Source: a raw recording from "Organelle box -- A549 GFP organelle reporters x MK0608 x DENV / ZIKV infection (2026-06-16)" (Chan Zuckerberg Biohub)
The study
Live human lung adenocarcinoma A549 cells, each well carrying one GFP organelle marker and one mCherry virus reporter, are imaged with or without dengue or Zika virus, and with the antiviral MK-0608 (blocks viral genome replication) or its solvent DMSO.

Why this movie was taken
It is one of 16 fields of the dengue plus 30 µM MK-0608 condition with this marker; the others are dengue plus DMSO, and uninfected with either. Nobody chose it for what it shows. Top left: GFP-TOMM20 (mitochondrial outer membrane), maximum projection, perhaps not spanning the cells' whole depth. Top right: label-free phase, one plane. Bottom left: mCherry pAL40, a dengue infection sensor; from general knowledge, such sensors sit in the endoplasmic reticulum and move into the nucleus once cut by viral protease. Bottom right: merge, GFP green, mCherry magenta. Spinning-disk confocal, 0.353 µm per pixel. Four frames, 0, 6, 12 and 18 h after the first; filming began a few hours after virus was added, dose not given. Cells may move, divide or detach between frames. Contrast is fixed (gamma 0.7; bright parts can saturate); bleaching, drift and focus are uncorrected.

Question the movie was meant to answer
With dengue virus and MK-0608 present, do the sensor's location, the mitochondria or the cells change over 18 h, and in which cells?

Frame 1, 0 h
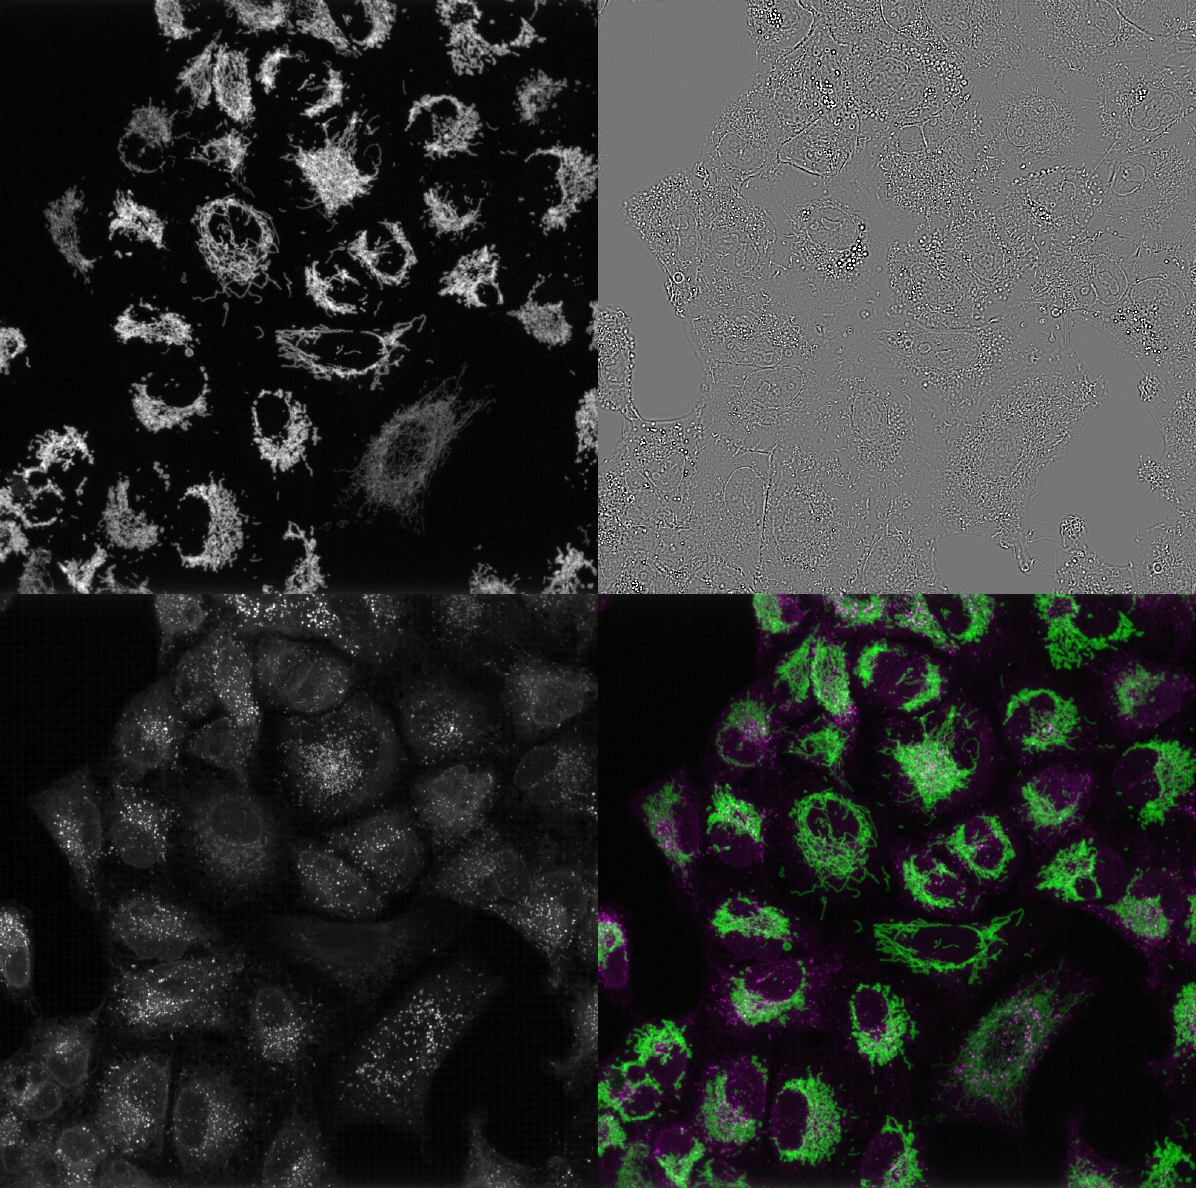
These A549 cells are lung epithelial tumour cells whose mitochondria, marked by GFP-TOMM20 on the outer membrane, are continually remodelled by fusion, fission and transport along microtubules. Dengue is known to enter by endocytosis, translate its polyprotein at the ER and replicate its RNA there, and its protease can cut mitofusins and so alter mitochondrial shape. The same protease should cut the mCherry sensor and send it into the nucleus. MK-0608 blocks genome copying, so protease should stay scarce even where virus has entered; the test is whether nuclei stay free of sensor accumulation.

At this start, the cells form a well-spread, nearly continuous sheet with a few gaps. No nucleus clearly outshines its cytoplasm: the sensor gives a faint cytoplasmic haze, with a rim around some nuclei that fits ER and nuclear envelope. Many cells also hold bright sensor puncta, probably lysosomes retaining degradation-resistant mCherry, or aggregates, rather than a sign of infection.

Mitochondria already differ between cells. Many gather in dense crescents beside the nucleus, with short rods and dots at the edges, while a few cells have long, open tubules, including a large, weakly expressing one. This variety precedes any visible sensor response, so each cell must be judged against its own start.

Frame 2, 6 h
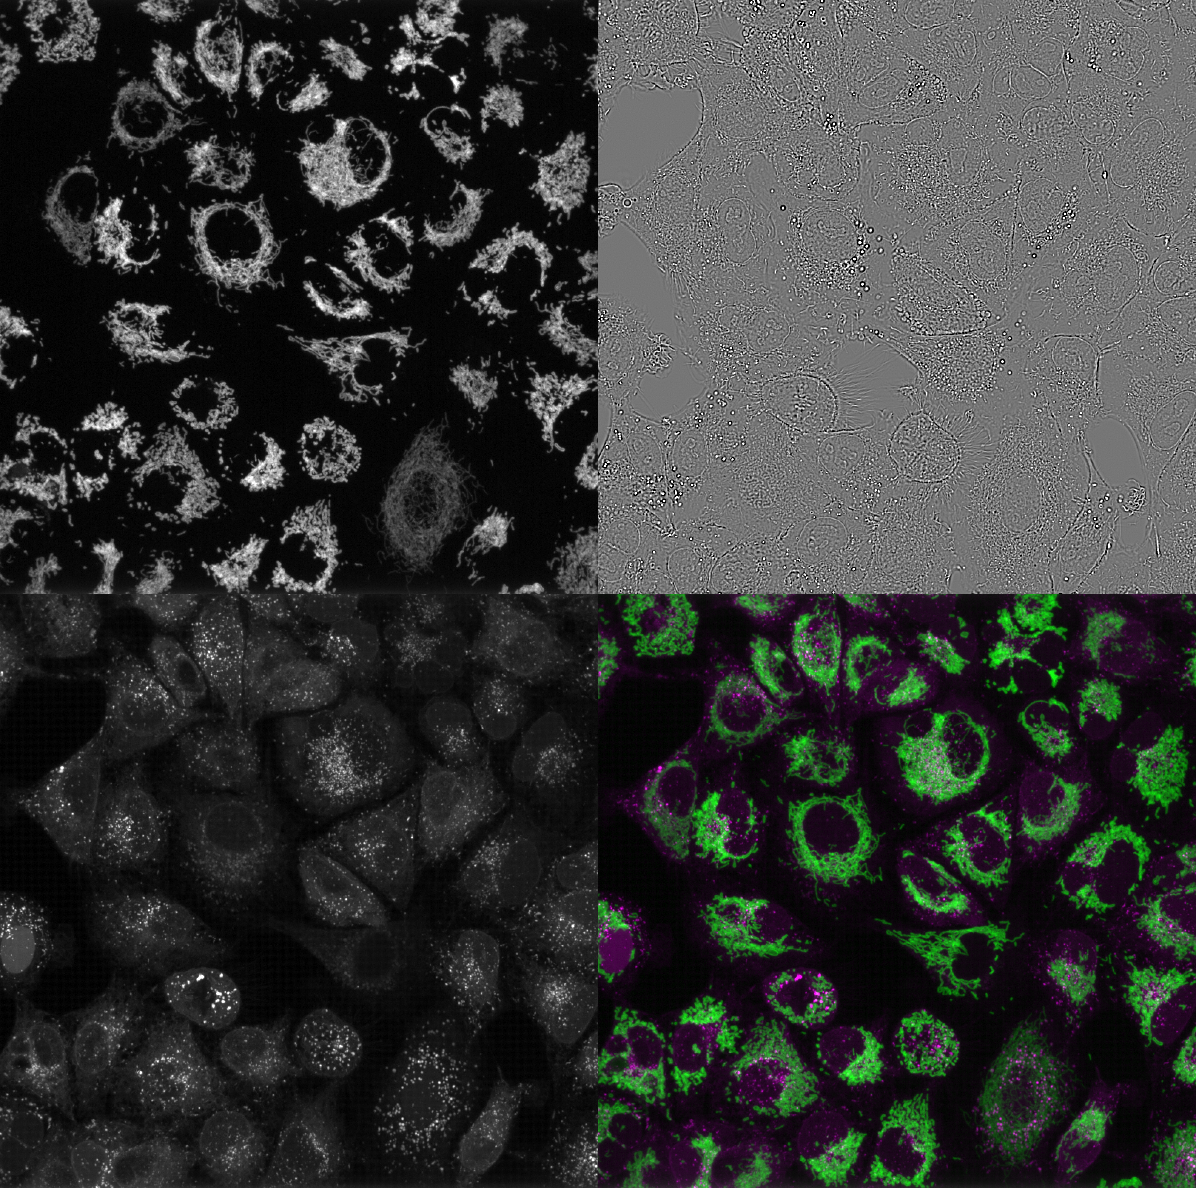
Most of the sheet carries on without a widespread sensor response, while two cells near its centre have rounded up, most likely to divide. Phase shows retraction fibres around both, the adhesive threads a cell leaves as it pulls in. In one, short mitochondrial pieces are scattered through the cell, as expected when mitotic CDK1 activates the fission protein Drp1. In the other, a bar nearly free of sensor crosses the middle, with mitochondrial fragments and large sensor clumps pushed to the periphery. That fits a metaphase plate, and an uninfected rounded cell in a vehicle field looks the same, so the clumps need not mean stress.

One cell at the left edge now has a nucleus clearly brighter in sensor than its cytoplasm, probably from protease cleavage, since uninfected fields with or without MK-0608 show no such nuclei. MK-0608 does not directly block translation of incoming genomes, so some protease can still form. Other nuclei show at most a faint haze, whereas two dengue fields without drug already hold roughly ten filled nuclei each. In another reporter line, dengue drove nuclear entry from about 8 h after infection [PMC9640912].

Most mitochondrial networks have only rearranged: a central cell's open tubules have drawn into a tighter perinuclear ring, and the large, weakly expressing cell keeps its long tubules.

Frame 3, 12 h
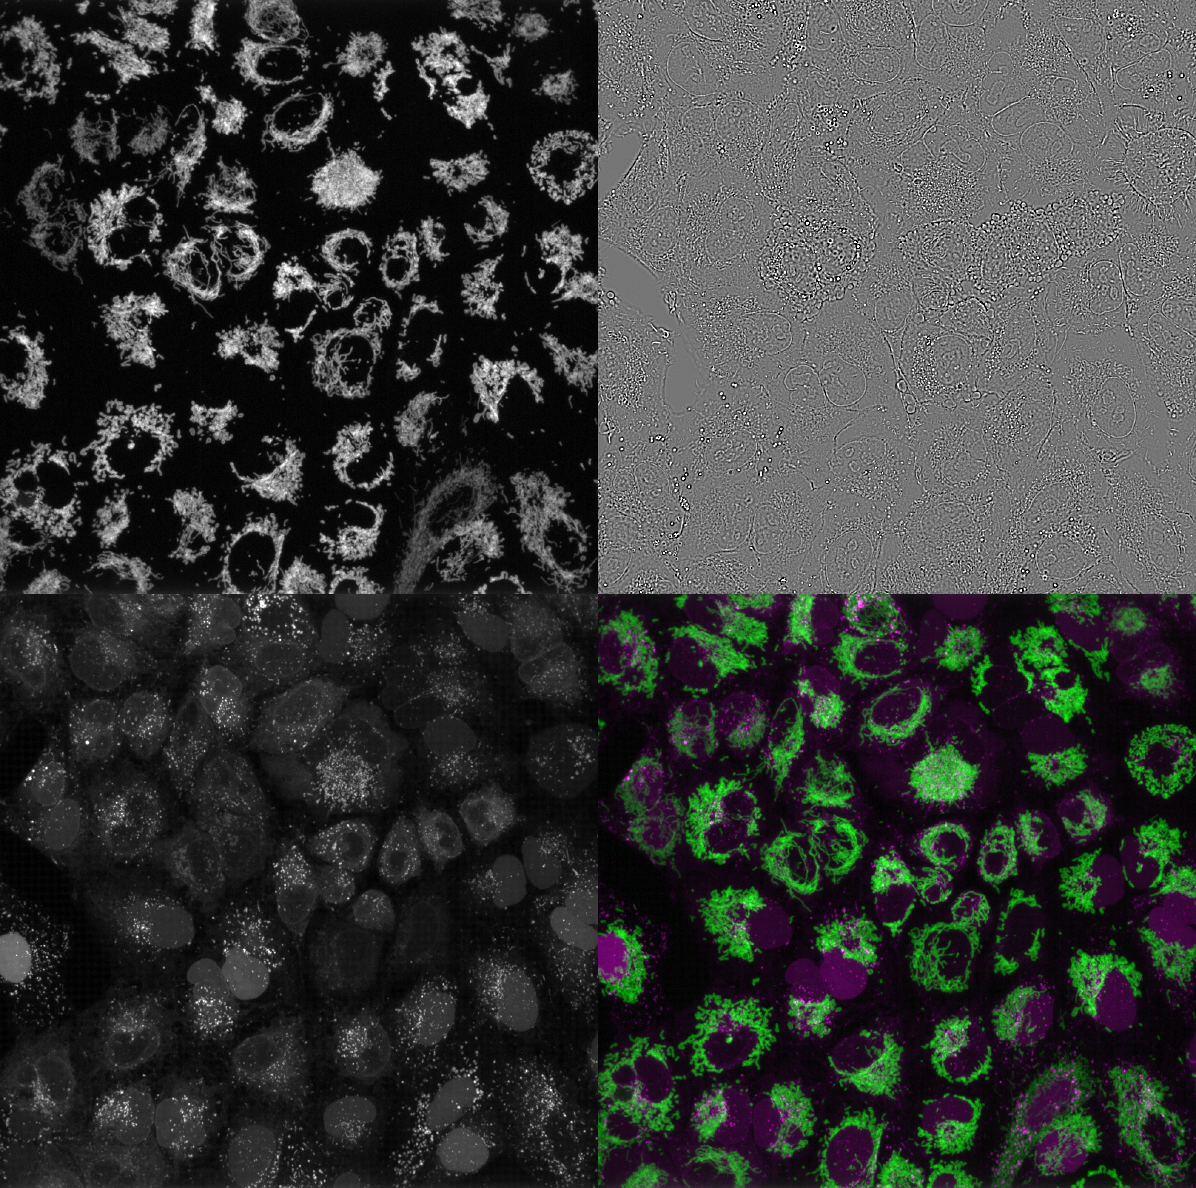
The sensor response has spread: about a third of the cells, especially in the lower half, along the right side and at the top edge, now hold a smooth nuclear mCherry signal well above their cytoplasm, and the early left-edge cell stays positive. Loss of ER signal as nuclei fill fits viral protease cleavage, and uninfected fields show almost none of it, which argues against free mCherry. In dengue fields without drug most nuclei are filled by now and about twice as bright, so the response here is weaker and probably later, as expected if MK-0608 only partly blocks replication; 30 µM is only a few times the 5 to 15 µM that halves flavivirus replication elsewhere [PMC4862633].

Mitochondria do not follow the sensor: on average their segments are no shorter near filled nuclei than elsewhere, and short rods in crescents also occur in uninfected cells. The clearest long tubules are in central cells whose sensor is dim overall, while one lower-left cell has many short fragments but little nuclear sensor.

A new cell has rounded up at the right edge, with retraction fibres and fragmented mitochondria. Its sensor haze fills the whole body, as cleaved mCherry would once the nuclear envelope opens, so a responding cell can probably still enter mitosis. Neither earlier rounded cell remains recognisable; a close pair of nuclei nearby could be daughters. Bead-like granules, probably surface blebs, now rim several central cells, yet uninfected cells show them too.

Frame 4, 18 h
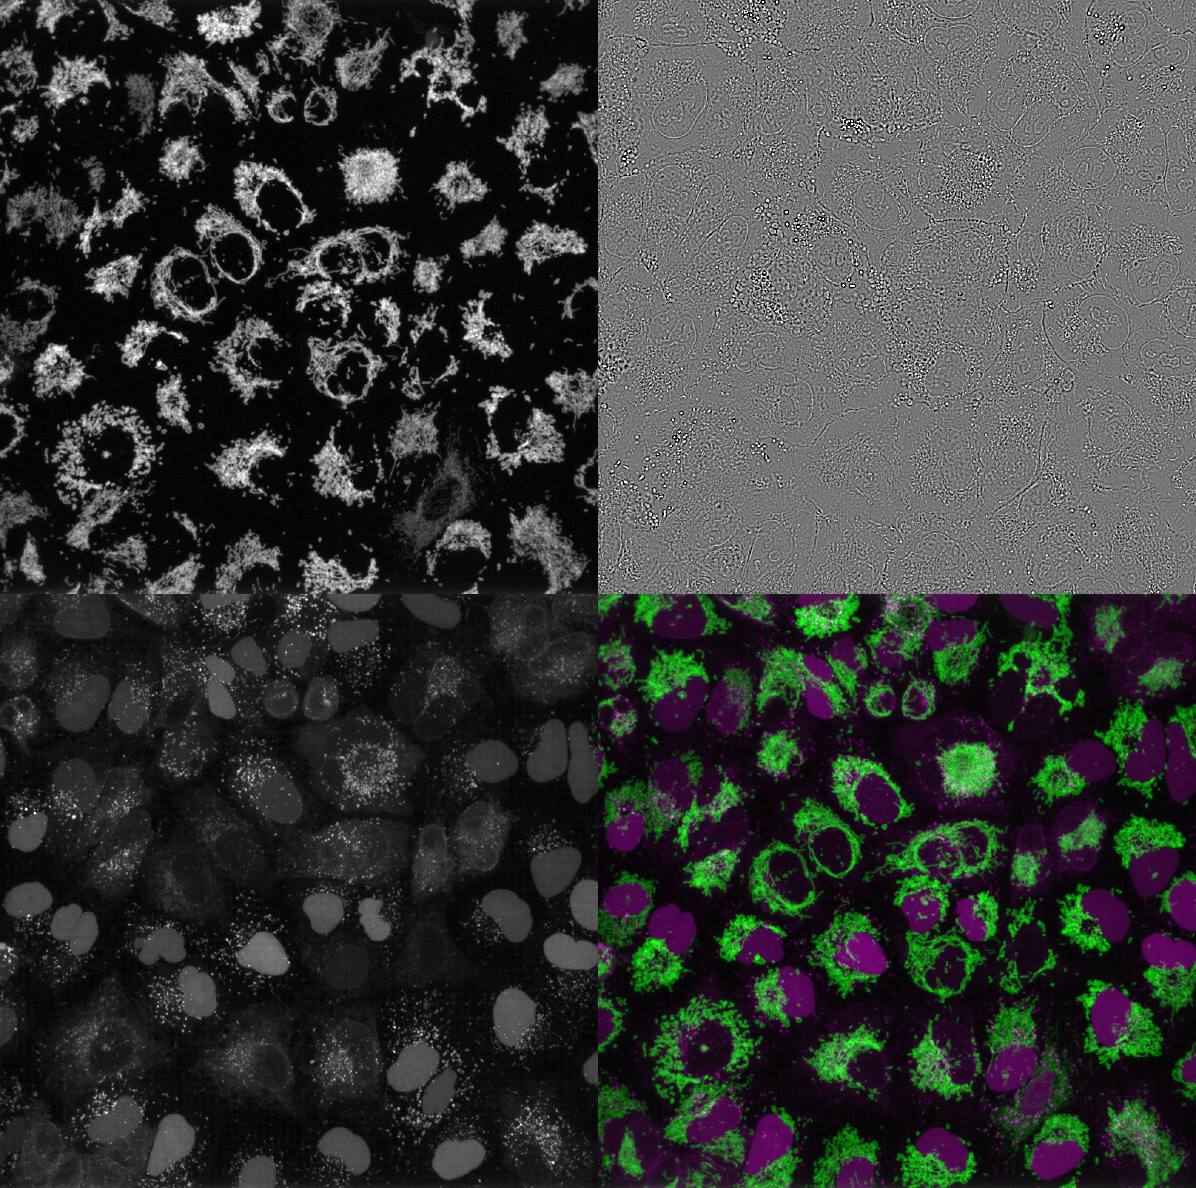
The sensor response keeps spreading and strengthening: smooth nuclear mCherry now fills roughly 60% of the cells, including several near the centre whose cytoplasm keeps little beyond puncta. Continuing protease cleavage is the likeliest cause, since uninfected fields with or without MK-0608 still show almost no filled nuclei. Without the drug nearly every infected cell is positive and its nucleus brighter, so MK-0608 appears to delay and limit the response without preventing viral translation. Some positive nuclei are notched or lobed, perhaps pressed by expanding ER or crowded organelles; lobes are more frequent in the drug-free dengue fields, but a few uninfected nuclei have them too.

Mitochondria in positive cells are mostly short rods massed beside the nucleus, but their length and thickness differ little from those of other cells, and they are not lost. A few central cells with dim nuclei keep long, looping tubules. The lower-left cell still has short, scattered mitochondria without nuclear sensor, so mitochondrial change and cleavage remain separable.

The sheet stays attached and has filled the left-hand gaps. The central refractile granules have thinned, arguing against widespread death. Where the right-edge cell had rounded, two adjacent nuclei now lie side by side, both filled with sensor: probably its daughters. Two small, adjacent, sensor-rimmed cells near the top could be daughters of an unseen division.

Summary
In A549 cells, an ER-anchored sensor should release mCherry into the nucleus once dengue protease, translated at the ER, cuts it. At 0 h the sensor gave faint cytoplasmic haze, rims around some nuclei and bright puncta, with no clear nuclear filling; mitochondria ranged from dense perinuclear crescents to open tubules. By 6 h one left-edge cell had a bright nucleus, and two central cells had rounded up with fragmented mitochondria, most likely for mitosis. By 12 h about a third of nuclei were filled, mainly in the lower half, along the right side and at the top edge. By 18 h roughly 60% were, often with little ER haze left but puncta retained. That exchange fits cleavage, and uninfected fields, with or without drug, show almost none of it. In two dengue fields without drug, about ten nuclei were filled at 6 h, most at 12 h and nearly all at 18 h, and more brightly. MK-0608 therefore appears to delay and weaken the response without keeping the sensor uncut, probably because incoming genomes were still translated and replication was incompletely blocked. Mitochondria showed no consistent change tied to nuclear sensor. The sheet grew denser, without widespread detachment.

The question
Largely answered for the sensor. Its location clearly changes: one nucleus at 6 h, about a third at 12 h and about 60% at 18 h, against none clear at 0 h. Negative cells persist, especially in the upper centre. A second field of this well behaves similarly. Mitochondria near filled nuclei are no shorter on average than elsewhere, and short rods in crescents occur in uninfected fields too, so no infection effect on mitochondrial shape is shown; subtle changes or changes in function could be missed. Most cells stay attached, and probable divisions occur, including one in a responding cell. The comparison rests on one well per condition and few fields, with different cell densities, so the size of the drug effect is uncertain; more wells, a viral RNA measure and shorter intervals are needed.

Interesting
1. A cell rounds up at the right edge at 12 h with sensor haze through its whole body, and two adjacent nuclei filled with sensor occupy that place at 18 h. Probably a cell with cleaved sensor divided and its daughters re-imported the freed mCherry. If so, filled nuclei can be inherited, and counting them overstates new infections. Moderate confidence, as six hours passed unseen. Test: frequent imaging with lineage tracking and viral NS3 staining.

2. A central long-tubule cell capped by refractile granules (0, 6 h) is replaced by two similar adjacent cells at 12 and 18 h, granules still nearby and nuclei sensor-poor. They are probably daughters, suggesting a lineage that escaped infection or expresses little sensor; the sensor was already dim at 0 h. Moderate confidence. Test: lineage tracking, then staining for viral NS3 and RNA.

3. The lower-left cell has short mitochondrial pieces spread around its nucleus at 12 and 18 h, without nuclear sensor. They are no thicker than in its neighbours, so fragmentation is likelier than swelling. This could be stress, infection the sensor missed, or drug toxicity (the related 2'-C-methyladenosine inhibits mitochondrial transcription [PMC5797030]); yet similar cells occur in drug-free dengue fields, so the drug is not required. The cause is a guess. Test: membrane-potential dye and mitochondrial transcripts, with and without MK-0608.

